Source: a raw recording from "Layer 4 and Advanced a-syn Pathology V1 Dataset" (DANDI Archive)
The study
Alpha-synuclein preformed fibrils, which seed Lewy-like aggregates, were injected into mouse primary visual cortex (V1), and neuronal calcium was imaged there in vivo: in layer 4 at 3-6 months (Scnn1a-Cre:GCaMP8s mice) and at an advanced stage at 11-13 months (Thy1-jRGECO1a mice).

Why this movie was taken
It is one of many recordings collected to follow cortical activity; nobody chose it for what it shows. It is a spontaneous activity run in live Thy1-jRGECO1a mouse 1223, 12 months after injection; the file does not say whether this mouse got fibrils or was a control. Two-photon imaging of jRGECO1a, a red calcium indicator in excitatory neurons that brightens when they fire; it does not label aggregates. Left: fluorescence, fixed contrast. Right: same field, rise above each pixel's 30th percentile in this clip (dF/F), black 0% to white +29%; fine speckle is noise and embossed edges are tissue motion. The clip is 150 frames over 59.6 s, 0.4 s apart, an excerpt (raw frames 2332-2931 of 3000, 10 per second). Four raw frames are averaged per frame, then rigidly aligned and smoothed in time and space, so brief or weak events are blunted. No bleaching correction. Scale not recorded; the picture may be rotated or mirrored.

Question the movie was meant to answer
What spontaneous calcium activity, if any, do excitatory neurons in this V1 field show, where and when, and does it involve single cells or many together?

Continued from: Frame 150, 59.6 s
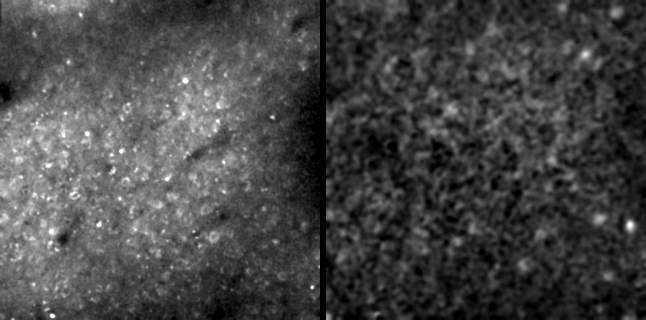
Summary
Excitatory neurons in this patch of visual cortex admit calcium when they spike; jRGECO1a brightens as it binds that calcium and dims within a fraction of a second once spiking stops (half-decay 0.11-0.18 s in other Thy1-jRGECO1a mice, PMC6181368). Without imposed stimulation, recurrent circuits and brain state probably drive this firing. Over the minute, small, scattered sets of somata replaced one another, usually within one to a few seconds. Three lower cells held plateaus of roughly 25-80% from about 2 to 5.6 s, so they probably spiked repeatedly, and fell almost together by 6.4 s. Isolated surges followed in a far-side soma at 18.8 s, a central ring-shaped soma at 20.8 s, two distant cells at 24.8 s, a triangular soma at the field's edge at 42.4-44.8 s, and a lower cell at 50.4 s. Many of these were the same few neurons firing again. Both cells and background were nearly silent at 9.6-10.0 and 28.8-29.2 s. Weak field-wide lifts and collapses of 5-10% recurred while the fixed texture of cells and spots mostly neither brightened nor blurred with them, so shared neuropil calcium explains them better than depth or laser shifts. Stray light is not excluded, and the lift near 31 s may be partly a brightness or focus change.

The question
There is spontaneous activity, at two levels. Single cells dominate: sparse, staggered bursts in individual excitatory neurons across the field, clearest at 18.8, 20.8, 24.8, 40.8, 42.4-44.8 and 50.4 s. About 4-5 of some 100 candidate cells were active at any moment and never more than about 12. The second level is probably shared: field-wide neuropil fluctuations, with slightly more coactivity among cells than chance predicts and more cells active when the diffuse signal was high. In other work neuropil signals in V1 are coherent over at least 200 micrometres (PMC5519560) and neuropil signals follow the local field potential (PMC9950142). Larger coactive sets appeared at 4.8-5.6, 44.4, 45.6, 52.4-52.8 and 54.0-54.4 s, but no network-wide burst of cell bodies occurred. Averaging and smoothing could hide brief events, and slight sideways motion may add some faint spots. Nothing here can be attributed to alpha-synuclein, because treatment is unknown and aggregates are unlabelled.

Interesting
A few neurons fired again and again. One lower cell was active at 2.0-5.6, 14.0, 38.8, 43.2, 50.4 and 56 s; a central one at 8.4, 16.8, 18.8, 20.8 and 28.0 s; an upper one at 16.8, 20.8, 26.0 and 32.8 s. This could mean a small population of highly excitable cells carries much of the spontaneous firing. I am confident they recurred, but the intervals are irregular and show no rhythm. Motion-corrected traces over the full 300 s, with locomotion and pupil recordings, would test this.

Several lower-field cells active together in the first 2.4 s were active together again at 53.6-54.4 s, and two adjacent ones that rose together at 1.2-2.0 s took opposite courses at 56.8-58.4 s. They may share an input without being rigidly coupled. I noticed the group after the fact, so I am only moderately sure it is an ensemble. Cross-correlations over the full run, then single-cell optogenetic stimulation, would test it.

Several compact, filled bright spots keep nearly the same brightness from 0.0 to 59.6 s. They could be indicator stored in lysosomes, known in Thy1-jRGECO1a lines (PMC6181368), or overfilled, unresponsive cells. I am confident they persist, but not what they are. Lysosomal (LAMP1) staining of the same tissue, with phosphorylated alpha-synuclein staining and age-matched controls, would distinguish indicator storage from any link to pathology.

